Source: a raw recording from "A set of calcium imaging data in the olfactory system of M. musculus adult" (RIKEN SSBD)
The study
A collection of in vivo two-photon GCaMP recordings from sensory neurons, their axon terminals in glomeruli, and mitral/tufted cells, made to compare activity during nasal airflow and during odors at several dilutions.

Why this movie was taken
It is one odor trial of many, probably field of view 1, trial 2 (our reading of the file name). A living, tracheotomized mouse gets artificial sniffing, one cycle per 0.6 s (inferred), and benzaldehyde 1:100 (inferred from the label) for 12 s. Onset is not recorded; about 55 s is inferred from signal timing in sampled trials of the series, so the end would be about 67 s. GCaMP3 (brighter when calcium rises) is in mitral/tufted cells, here inferred to be dendrites in glomeruli. Both panels show the same 417 x 24 µm strip. Top: fluorescence (gray). Bottom: dF/F against the mean of 48-53 s; black no change, red to yellow to white increase, blue to cyan decrease. 267 frames, 0.105 s apart, each the mean of 3 scans, cover 48.0-75.9 s of an 81 s recording. The map is blurred by 4 µm; motion and bleaching are not corrected, so brain movement can mimic signal changes.

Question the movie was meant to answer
Does calcium signal change along the strip around the odor exposure, and if so where, when and in which direction?

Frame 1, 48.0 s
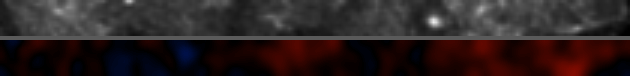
Mitral and tufted cells, the output neurons of the olfactory bulb, are being filmed at rest, before the inferred odor onset. Each typically sends an apical dendrite into one glomerulus, where it branches into a tuft and receives glutamate from the axons of sensory neurons sharing one odorant receptor. GCaMP3 reports calcium entering these dendrites through glutamate receptors and voltage-gated channels during synaptic drive and spiking. Periglomerular and short-axon cells add inhibition, so an odor can excite some glomeruli and suppress others.

Here the GCaMP3-filled neuropil forms broad, mottled brighter patches separated by dimmer gaps, as expected if the strip crosses several glomerular tufts; a compact spot about 10 µm wide is probably a small tufted cell body or a thick dendrite in cross-section. Artificial sniffing should already be drawing air over the epithelium, and in other work airflow alone can drive these cells. Calcium now lies close to its baseline mean, slightly raised over the neuropil around and beyond the compact spot and slightly lowered in a few small patches elsewhere. That could be ongoing or sniff-linked activity, but a single frame cannot separate it from noise, bleaching or brain movement. Benzaldehyde will test which tufts depart from this state.

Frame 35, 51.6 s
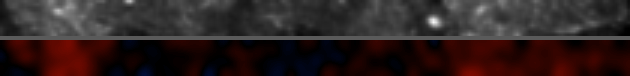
The mitral/tufted dendrites are not silent at rest: the artificial sniff paces them. Their GCaMP3 signal rises and falls about every 0.6 s, by roughly 6% either side of baseline in the tuft at the end opposite the compact spot, 4% in the tuft beyond the spot and 3% in the darker gap beside it, with a weaker ripple in the center. No odor should be present yet, so each puff of air probably excites sensory neurons, whose sensitivity to air pressure is thought to be the main source of respiration-locked activity in the bulb (PMC8007577). In other work such locking is seen by calcium imaging in most tufted cells but few mitral cells (PMC7378796), so tufted dendrites probably contribute much of it.

The tuft beyond the spot peaks nearly 0.1 s after the opposite tuft, so the glomeruli receive or process the same puff at different times. Peak size varies from cycle to cycle, leaving room for spontaneous input. The compact spot stays in place and does not follow the rhythm, which argues against the pump simply moving the brain. The slight elevation at 48.0 s was one point in this cycle.

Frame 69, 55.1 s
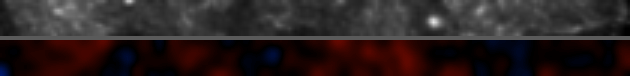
The mitral/tufted dendrites keep their sniff-paced resting rhythm as the inferred odor onset arrives, and no tuft has begun a sustained rise or fall. The tuft opposite the compact spot still swings by about 6% and the tuft beyond the spot by about 4% every 0.6 s, the latter again a little later in the cycle. The gap beside the spot follows with its own peaks of up to about 10%, so it holds active neuropil, probably another glomerulus, although it looks dim. Cycle-to-cycle differences are modest; the lowest point is a dip of about 10% in the tuft beyond the spot near 54.9 s, after a cycle with almost no peak. Regional differences in timing, and a compact spot that does not oscillate, favor local synaptic drive over uniform brightness changes or movement.

If benzaldehyde has just been switched on, it probably still has to reach the epithelium, bind receptors and start the sensory neurons' cAMP cascade before glutamate release and GCaMP3's rise can show. An unchanged rhythm now therefore says nothing about which glomeruli are responsive.

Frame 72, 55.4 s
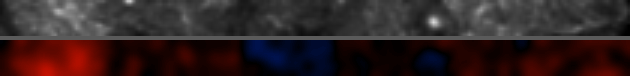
The mitral/tufted dendrites at the end opposite the compact spot abruptly load with calcium, the first change that clearly exceeds the resting sniff rhythm. Their GCaMP3 signal reaches an ordinary trough just below baseline by 55.3 s, then jumps within about 0.1 s to the strongest rise so far, across roughly 60 µm with a fairly distinct inner edge. That extent suits one glomerular tuft whose dendrites receive a common volley of glutamate and probably spike together. The same fine processes brighten in place while the rest of the strip stays near baseline, which argues against sideways movement.

The rise starts where the next sniff-driven rise was due, so benzaldehyde carried in by that inhalation is the likely trigger. A single frame cannot yet exclude a spontaneous or airflow-driven burst, and the inferred onset cannot give a latency. The central neuropil is only a few percent below baseline, within its resting fluctuations, so nothing here shows inhibition.

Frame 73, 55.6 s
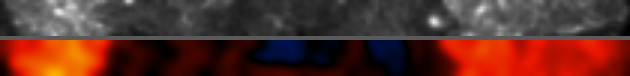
A second group of mitral/tufted dendrites now joins the first, so the response involves at least two separated parts of the strip. The neuropil beyond the compact spot was barely above baseline at 55.4 s, yet within about 0.2 s its GCaMP3 signal rises strongly across roughly 120 µm, with a sharp edge beside the spot. That width could be one large glomerulus or two neighbours. The first tuft keeps loading with calcium and remains the strongest.

Near-synchronous recruitment of distant tufts makes an isolated local burst less likely and fits odor-laden air reaching several receptor types in one inhalation. The second tuft's lag probably reflects weaker or later sensory input, though local inhibition could also delay it. The compact spot itself stays near baseline, so it may belong to a cell not driven by this input. The intervening neuropil stays flat or weakly lowered, no more than before, so new suppression is not established.

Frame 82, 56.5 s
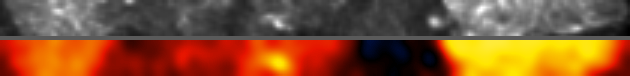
The mitral/tufted dendrites now respond in two pulses, and a third, central group joins in. GCaMP3 signal in both outer tufts peaks around 55.7 s, sags by 56.0 s, then jumps again by 56.2 s. The second pulse exceeds the first, and the tuft beyond the compact spot is now the strongest. Pulses roughly 0.6 s apart continue the rhythm these tufts kept at rest, many times larger, so each inhalation probably delivers a fresh volley of sensory glutamate now carrying odor. The second adds to calcium, and GCaMP3 signal, not yet cleared.

The central neuropil rises by 55.8 s, ebbs, and surges again by 56.4 s, trailing the outer tufts by about 0.2 s both times. Its brightest point is a short process, probably a dendrite. Later or weaker sensory input could explain the lag, as could delayed release from inhibition.

The gap beside the spot does not join. Its resting sniff peak was last seen at 55.1 s, and it now stays flat or faintly lowered through two inhalations. Odor-driven inhibition could be silencing it, though two missed peaks are too few to be sure. These regional differences argue against whole-field movement.

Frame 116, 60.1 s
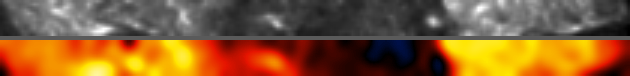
The mitral/tufted population keeps firing in time with the sniff while its groups diverge. Both outer tufts pulse at every inhalation, about every 0.6 s: the tuft beyond the compact spot swings roughly between +45% and +80%, never clearing its calcium between volleys, and the first tuft peaks near 57.6 s and then loses about a quarter of its signal. Sensory drive is therefore rhythmic, not a steady plateau.

Dendrites just inward of the first tuft do something different. They load gradually over several sniffs until about 59.4 s and then hold, and their own ripple peaks about 0.3 s after the first tuft, roughly half a cycle late. A slow build and a late phase suggest calcium summing across volleys with later sensory input, or inhibition from the early neighbors that delays their firing in each cycle. A patch at the tuft's inner border becomes one of the strongest responders.

The central neuropil fades toward baseline from its side nearest the spot, although its short process stays raised. Receptor adaptation or lateral inhibition could cause this. The gap stays near baseline, but its resting sniff peaks are almost gone while airflow continues, which suggests suppression.

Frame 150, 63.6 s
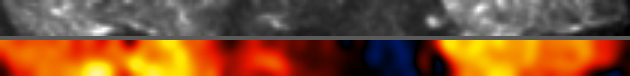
The two outer tufts stay strongly driven at every sniff, but the response of the tuft beyond the compact spot weakens steadily. Its cycle-averaged GCaMP3 rise falls from about 62% to 45%, and both peaks and troughs drop, so each inhalation leaves less calcium behind. Habituation of glomerular odor responses after longer exposure has been traced mainly to the sensory neurons in the nose, while their terminals still drove the glomeruli (PMC4585128); adaptation there is a plausible cause, with growing inhibition as an alternative. The dendrites inward of the first tuft and the border patch hold their level, still pulsing half a cycle out of step, so uniform bleaching cannot explain the decline. The central short process fades gradually but stays above baseline.

The gap beside the spot rises briefly near 61.5 s, then sits about 4% below baseline across roughly 30 µm from 62.5 s through now, with no clear sniff peaks. The decrease alone is small enough for focus drift. Losing a rhythm it had at rest, while neighbors pulse strongly, fits suppression by periglomerular or short-axon cells better.

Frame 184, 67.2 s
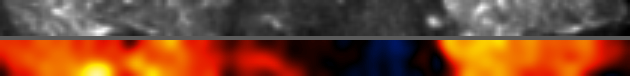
The mitral/tufted dendrites keep answering each sniff up to the inferred end of the odor, but the groups weaken at different rates. The tuft beyond the compact spot goes on easing: its peaks fall from about 60% to 51%, and the first tuft declines slightly with it. The dendrites inward of the first tuft hold their cycle average near 75% until about 65.5 s, then lose about a fifth of it. They look weakest at 67.2 s partly because they are in their own trough while the outer tufts peak, half a cycle apart. The small patch at the tuft's inner border fades much less. These unequal declines fit receptor-specific adaptation or local inhibition better than uniform bleaching. The central process weakens further, and its neighbors sit near baseline.

The gap beside the spot stays slightly lowered and has no detectable sniff rhythm, although air still flows. Lasting suppression of its resting activity is now the likelier reading, and a small focus shift would not erase a rhythm.

No abrupt fall marks odor offset. Lingering odor, continued transduction and slow calcium or GCaMP3 decay could all delay one, and the offset time is itself only inferred.

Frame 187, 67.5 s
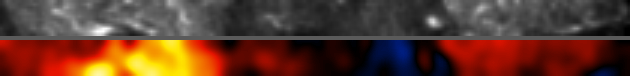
The mitral/tufted population swings through another sniff cycle, and nothing yet shows that the odor has ended. The tuft beyond the compact spot loses well over half its GCaMP3 rise within about 0.3 s, from 51% to 16%, and the outer part of the first tuft falls alongside it. Both drops have the speed and size of the troughs after every earlier inhalation; the far tuft fell to 21% one cycle before, so it is only a little lower now. Calcium extrusion and GCaMP3 unbinding between glutamate volleys are enough to explain this. A first sign of odor withdrawal is possible, but only a missing next volley could show it.

The dendrites inward of the first tuft move the opposite way, climbing from 67.3 s, while the border patch stays high. That is their usual late phase, about half a cycle behind the outer tuft, and they reach the level of their previous peak. Their consistent counter-rhythm suggests that they belong to a different glomerulus with later input or stronger inhibition during the early part of the sniff. Steady landmarks argue against sideways movement. The gap beside the spot stays weakly lowered and silent.

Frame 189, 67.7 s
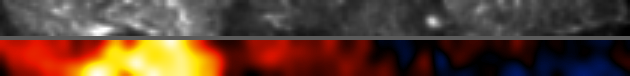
The mitral/tufted tuft beyond the compact spot now misses a volley. One sniff cycle earlier it had already climbed back to 46%; this time its GCaMP3 rise drains to baseline, with small patches just below. Sensory drive to this glomerulus has probably been withdrawn because benzaldehyde is gone or nearly gone. The fall is no faster than after earlier peaks, so calcium clearance and GCaMP3 unbinding can account for it. The outer first tuft still pulses, but at 29% instead of about 50%, which fits residual odor or air alone driving a weaker volley.

The dendrites inward of the first tuft do the reverse. They should be turning down in their usual counter-rhythm, yet they keep loading with calcium to about 99%, above any earlier peak, and their strong zone widens and fills in. Release from lateral inhibition as the far tuft falls silent could explain this, as could an off-response in their own sensory input. The gap beside the spot rises slightly above baseline for the first time in several seconds, which also fits relief from inhibition and argues against bleaching as the cause of its dip.

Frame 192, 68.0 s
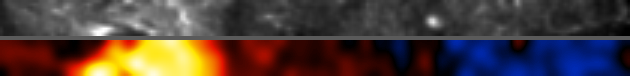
The mitral/tufted responses now separate into one persisting group and several falling ones. Dendrites in the outer first tuft lose most of their remaining GCaMP3 rise over about 0.3 s, reaching baseline near the inner part, and the central neuropil fades more mildly. The gain I noted at 67.7 s was therefore brief, probably one late volley from residual odor or airflow. Lasting disinhibition explains it poorly, because these regions fall while the far tuft stays quiet.

That far tuft sinks further, its undershoot spreading from scattered patches to almost its whole width and stopping near the spot-side border. A drop this quick and confined to the tuft fits inhibition or loss of resting and airflow-driven input better than slow bleaching, although local focus drift remains possible.

The dendrites inward of the first tuft and the border patch stop climbing but hold high. Calcium would normally be cleared, so continued synaptic drive or firing probably sustains them, partly helped by slow GCaMP3 decay.

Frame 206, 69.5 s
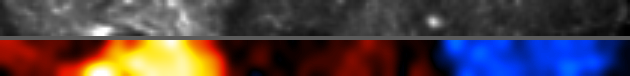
The mitral/tufted population settles into two opposite after-odor states. Dendrites inward of the first tuft and the border patch hold their high GCaMP3 signal for another 1.5 s with no decay. Calcium clearance and GCaMP3 unbinding should have lowered it by now, so continuing sensory input, recurrent excitation within the glomerulus or lasting disinhibition probably keeps these cells active.

The far tuft keeps sinking smoothly to about 23% below baseline, well under its deepest resting trough of 10%, and the sniff rhythm it had before the odor is gone. The outer first tuft still ripples with the sniff, so air is still arriving. The far tuft has therefore probably lost its airflow-driven resting activity, through inhibition, after-hyperpolarization or sensory neurons left unresponsive by the odor. A focus shift could lower the floor, but would not by itself select one tuft's rhythm.

The gap beside the spot, silent during the odor, becomes active again: after small rises near 67.8 and 68.5 s it bursts to about 26% at 69.0 s, then returns near baseline by 69.3 s. A rebound from suppression, driven by airflow or spontaneous input, would explain its size.

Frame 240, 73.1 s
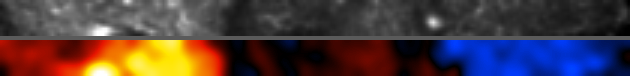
The mitral/tufted population keeps its two opposite after-odor states, but both begin to relax. The dendrites inward of the first tuft lose about a quarter of their GCaMP3 rise, mostly by about 71.3 s, then nearly level off, while the border patch barely fades. Clearance alone should have removed far more signal in 3.6 s, so some synaptic drive or firing probably continues, gradually losing strength through adaptation or returning inhibition.

The far tuft holds near 23% below baseline until about 71.5 s, then slowly climbs to about 17% below, and a weak sniff ripple reappears in it. Several seconds below baseline make a brief spike after-hyperpolarization an unlikely sole cause; inhibition that wears off, or sensory neurons regaining their response to airflow, fits better. Bleaching would not reverse, and a lasting tilt would not bring back a rhythm.

The gap beside the spot again follows the sniff, with small peaks in most cycles and a larger one of about 16% near 72.6 s, so its resting drive has returned. The outer first tuft also pulses while staying mildly raised. The center lies near baseline.

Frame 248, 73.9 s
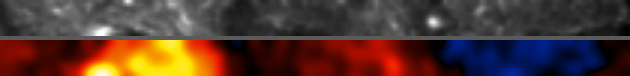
The mitral/tufted dendrites in the gap beside the compact spot, suppressed during the odor, fire a strong burst about 7 s after the inferred odor end. Their GCaMP3 signal climbs from about 3% to 23% between 73.4 and 73.8 s across roughly 50 µm, strongest along a slanted fine process about 30 µm from the spot. This is not the short central process that joined the odor response, which lies about 75 µm farther inward and rises only a few percent now. The burst falls on a sniff peak and is larger than any peak before the odor, so an airflow volley probably drives dendrites that have become more excitable, perhaps as inhibition fades; spontaneous input could add to it. Steady landmarks argue against movement.

The far tuft's undershoot becomes shallower, from about 19% to 8% below baseline, much of it in the last 0.1 s, continuing the slow climb on the rising part of a sniff. Waning inhibition or returning sensory drive could restore its activity. The dendrites inward of the first tuft dip by about a quarter and regain most of it, and the border patch loses some signal, so their persistent activity is weakening.

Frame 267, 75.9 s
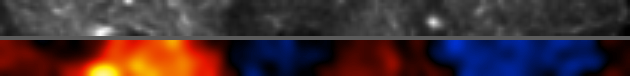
The dendrites in the gap beside the compact spot keep firing with the sniff to the end of the clip, about 9 s after the inferred offset. Their GCaMP3 signal peaks again at about 74.4, 75.1 and 75.6 s, close to one sniff apart, at roughly 22%, 11% and 23%. The third peak lies along the same slanted process and is largely over by 75.9 s. The inhalations therefore recruit them cycle by cycle with variable strength, as at rest but more strongly, which suggests rebound excitability after the odor-time suppression.

The far tuft keeps recovering: its cycle average is now only 6-8% below baseline, and it again swings with the sniff, briefly reaching -3%. Gradual return of its airflow-driven activity fits a temporary suppression better than bleaching or a fixed focus shift, though it is not complete. The dendrites inward of the first tuft fall to about half of baseline above rest, and the border patch also declines, from about 92% to 75%. Their activity still outlasts the odor but is running down.

Between those dendrites and the gap, a weak patchy decrease of a few percent comes and goes. It is within the resting fluctuations, so it is not evidence of new suppression.

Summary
Mitral/tufted dendrites collect glutamate from sensory axons in glomeruli, local interneurons shape their response, and GCaMP3 reports the resulting calcium. Before the odor the two outer tufts and the gap beside the compact spot already pulsed by 3-6% about every 0.6 s, the inferred sniff cycle. At 55.4 s the tuft opposite the spot loaded with calcium, followed by the tuft beyond the spot at 55.6 s and the central neuropil by 55.8 s. Both outer tufts then pulsed at every sniff through the odor, swinging over about 30 points while slowly declining. Dendrites inward of the first tuft built up until about 59.4 s and peaked half a cycle later; the center faded, and the gap lost its resting rhythm.

The far tuft missed its volley at about 67.7 s, sank to about 23% below baseline without its sniff rhythm, and recovered slowly from about 72 s. The inward dendrites rose to about 110% and then ran down to about 50% by 75.9 s. The gap resumed sniff-timed bursts, larger than before, including at 69.0, 73.8 and 75.6 s.

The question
Yes, calcium signal changes along the strip, and the movie answers where, when and in which direction clearly. Against small fluctuations at 48.0 s, both outer groups rise strongly from 55.4-55.6 s and remain raised at 67.2 s, while the gap is weakly lowered and loses its sniff peaks. By 68.0 s the far tuft lies below baseline and the inward dendrites are near their highest signal; this opposition persists, weaker on both sides, at 75.9 s. Three other benzaldehyde trials of the same field show the same pattern, onsets within about 0.3 s, so chance drift in this trial cannot explain it. Landmarks move sideways by only about 1 µm, and the spot does not follow the resting sniff rhythm. The odor window was inferred from signal timing, so the match is not independent evidence, and without an air-only control the dependence on benzaldehyde itself remains unproven.

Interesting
1. Odor and airflow share one rhythm. Each tuft keeps its own phase, and during the odor both outer tufts peak about 0.1 s earlier in the cycle than at rest, in all four trials. Stronger input may reach threshold sooner, while later glomeruli may be delayed by inhibition; a changed waveform could add to the shift. I am confident of the timing and unsure of the cause. Recording the sniff pump and imaging sensory terminals would test it.

2. Airflow-driven activity can be switched off: in the gap during the odor, in the far tuft after it. In both, the rhythm vanishes or nearly so while other tufts still pulse, then returns, which is hard to explain by tilt or bleaching. Lateral inhibition is plausible for the gap; inhibition or adapted sensory neurons for the far tuft. Confidence is good for the loss, moderate for inhibition. Blocking GABA receptors and imaging sensory terminals would separate these.

3. The inward dendrites jump as odor drive apparently ends and outlast it by more than 8 s. In other work mitral cells respond longer to one inhalation than superficial tufted cells (about 1.3 against 0.8 s, PMC6597857), still too short alone. Disinhibition, an off-response in their sensory axons or recurrent excitation could explain this. I am confident of the signal and unsure of the mechanism.

